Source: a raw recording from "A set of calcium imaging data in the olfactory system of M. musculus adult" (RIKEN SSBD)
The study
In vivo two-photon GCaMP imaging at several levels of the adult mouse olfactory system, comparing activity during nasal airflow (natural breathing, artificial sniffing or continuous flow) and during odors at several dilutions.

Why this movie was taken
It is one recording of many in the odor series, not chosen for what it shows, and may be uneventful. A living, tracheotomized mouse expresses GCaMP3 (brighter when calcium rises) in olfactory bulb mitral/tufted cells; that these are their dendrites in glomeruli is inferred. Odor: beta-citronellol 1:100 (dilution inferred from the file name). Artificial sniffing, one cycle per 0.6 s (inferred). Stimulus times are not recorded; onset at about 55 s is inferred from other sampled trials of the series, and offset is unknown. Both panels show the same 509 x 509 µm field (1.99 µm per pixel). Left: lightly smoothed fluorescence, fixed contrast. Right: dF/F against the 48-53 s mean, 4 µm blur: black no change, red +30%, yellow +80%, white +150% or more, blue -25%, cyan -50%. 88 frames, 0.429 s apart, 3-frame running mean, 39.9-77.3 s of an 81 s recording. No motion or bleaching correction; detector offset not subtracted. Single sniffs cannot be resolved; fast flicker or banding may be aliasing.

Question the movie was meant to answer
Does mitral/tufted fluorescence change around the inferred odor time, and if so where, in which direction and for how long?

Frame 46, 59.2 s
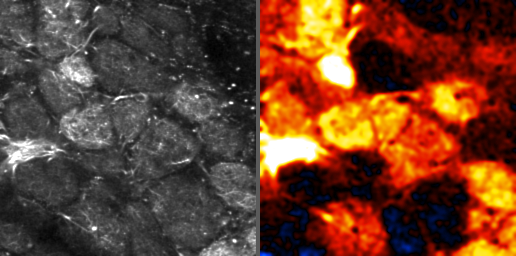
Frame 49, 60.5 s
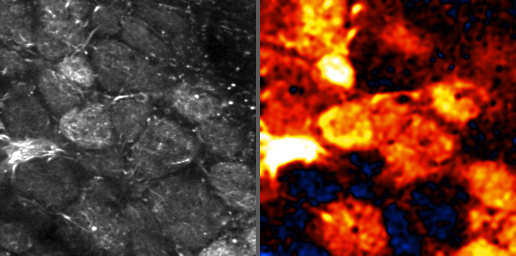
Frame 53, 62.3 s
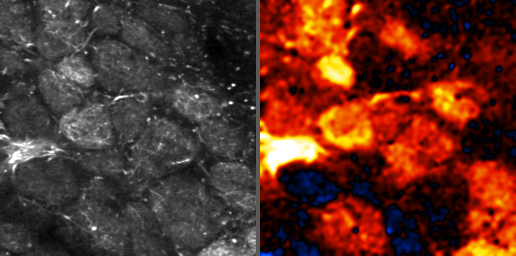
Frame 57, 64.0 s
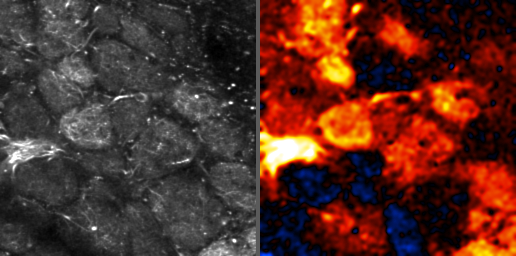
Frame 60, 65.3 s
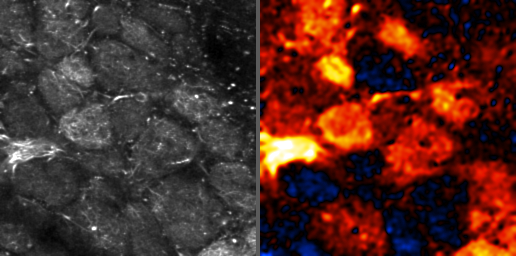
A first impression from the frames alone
Slow-ramping glomerulus outlasts the collapse and briefly regains calcium after it. Seen: mitral/tufted calcium is near baseline when the other glomeruli fire at 55.4-56.2 s. It then climbs for about 9 s to roughly +50%. It only slips while the field collapses at 67.4-68.7 s, is slightly brighter again at 69.6 s, and fades by about 75 s. Known: slow, facilitating glutamate input to some glomeruli has been reported, and GCaMP3 clears faster than this tail. Inference: the ramp could come from slowly accumulating ligand, an odor metabolite or contaminant, recurrent excitation, or gradual disinhibition. The small regain near probable offset looks like release from inhibition by neighbours that have just fallen silent, which would add an off component to an on-ramp. The notes report that the ramp and outlasting recur in a second trial.

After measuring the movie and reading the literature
One glomerulus ramps slowly and outlasts the odor response
In both of two trials with the same odor, one smell-processing unit of the mouse olfactory bulb brightened seconds after its neighbours and stayed bright for several seconds after they went dark; the small extra rise near the end came at different times in the two trials and is no larger than the unit's own earlier fluctuations.

The tests that would name a cause (sensory-terminal or glutamate imaging, an odor concentration trace, valve times) could not be run. What follows is one glomerulus in one field, seen in two of two trials of one odor.

Most responding glomeruli switch on together at about 55.4 s, adapt, and go dark at 67.4-68.7 s. One elongated glomerulus at the upper edge does not. I outlined it on this movie's late tail and applied the outline unchanged to the repeat. A search of all responding pixels then found it to be the only sizeable patch that both starts late and keeps over half its plateau after the collapse, in 2 of 2 trials. Smaller tails occur in two other patches.

Its core crosses threshold at 57.5-58.8 s depending on background correction, and reaches half its peak at 59.7-60.9 s, 4-5 s after its neighbours. When they reach zero it is still at +41% and +52%, and it halves only at 71.6 and 71.9 s. The sensor, drift and stray light do not explain the ramp and tail. The movie is a 3-frame running mean, which can blur onsets by a frame but cannot create a tail of seconds.

The "regain" is present in both trials but does not hold as an off response. It peaks 1.3 s apart although the collapse falls on the same frames. It is 3.7 and 5.2 times the pre-stimulus variation, in windows chosen after the fact, but only 1.1 and 1.8 times the variation of the preceding ramp, and it largely averages out.

Against my reading: subtracting the surround makes the core dip 16-18% early in both trials, as inhibition would. The dip is absent in raw signal and weak or absent against quiet areas, so it is unresolved. The lack of a large release at collapse is not decisive, because odor drive may stop at the same moment.

The favoured explanation, inferred, is slow excitatory drive. The nearest paper opened, PMC8059884, shows slowly facilitating glutamate rises and prolonged returns in some glomeruli, mirrored by mitral/tufted calcium; PMC8578712 shows distinct slow patterns after postsynaptic block. Metabolites give delayed responses, but by 50-200 ms (preprint PMC13684750). Off responses in mitral/tufted glomeruli are already published (PMC13066794). What remains new is one more, rather extreme, example.

The probable source (Iwata et al. 2017, inferred) could not be opened, so whether its Figure S4 shows this glomerulus is unknown.

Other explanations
1. Release from inhibition at offset (regain): about 0.15. For: a rise within about 2 s of collapse in 2 of 2 trials. Against: 1.3 s mismatch; the rise is ordinary for this ROI; after collapse the core is down 0.15 (main) or up 0.05 (repeat), then down 0.09-0.10 in both. Not decisive: odor drive may end at the same moment and hide a release.
2. Inhibition that lifts during the ramp: about 0.25. For: the target climbs while neighbours adapt, and core minus ring dips to -0.18 and -0.16 (7-8 SD) at 55.8-57.9 s. Half-ring correction leaves -0.07 and -0.06 (about 3 SD). Against: the raw core never falls below +0.01, and relative to two quiet areas the dip is absent in main and -0.02 to -0.11 in the repeat. Whether the core was suppressed under stray light is unresolved.
3. A metabolite, contaminant or slow clearance (forms of the best explanation): not separable from receptor kinetics or recurrent excitation. Generic lingering odor is unlikely: tuft, peaking above +300%, is near zero by 69.1-69.5 s in main, though a minor ligand remains open.
4. Indicator lag: below 0.05; the same indicator falls faster in neighbours.
5. Drift, focus or stray light for the ramp and tail: below 0.05; the ring is near 0.02 when the ROI is about 0.5. Stray light does blur the onset.
6. Sniff aliasing for the bump: about 0.1; alias 1.5 s, target fluctuations 2.6-4 s, not excluded.

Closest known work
PMC8059884 (opened at passages): nearest. Same: single glomeruli with slow facilitating rises and prolonged returns after offset at mitral/tufted dendrites, closely similar in glutamate and calcium. Differs: 2-4 s odors; the passages read do not describe a seconds-late half-rise combined with a tail of several seconds. What is left as new is only this odor-glomerulus example and its degree.

PMC8578712 (opened at passages): slow patterns remain after blocking postsynaptic excitation; measured glutamate.

PMC13066794 (opened at passages): mitral/tufted glomerular off responses after 5 s odors, with release from inhibition suggested. Differs: largely separate on and off ensembles.

PMC13684750 (preprint, opened at passages): metabolites give delayed, weakly modulated responses, delayed 50-200 ms.

PMC9352350, PMC7335155 (opened for search words): no matching time course found. 

PMC3578271, PMC4585128 (abstract only): offset-coding juxtaglomerular neurons; habituation after prolonged odor.

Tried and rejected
Drift, saturation and surround contamination as the cause of ramp and tail. Row banding: the bump is in all four row bands. A shared 3 s alias: phase maps inconsistent, while several responders show the expected 1.5 s alias. A field-wide regain: most responders fall, but a slight rise occurs at the lower edge in main and in a large lower-right glomerulus in the repeat. Averaging: the supplied movie is already a 3-frame running mean, so neighbouring points are not independent. It can smear onset or collapse by about a frame and shape small bumps, but cannot make a 4 s tail. Taking every third frame keeps a main bump of 0.09 or less in each of three phases; the repeat keeps clear bumps of 0.14 and 0.08 in two phases and almost none in the third. Raw frames were not available.

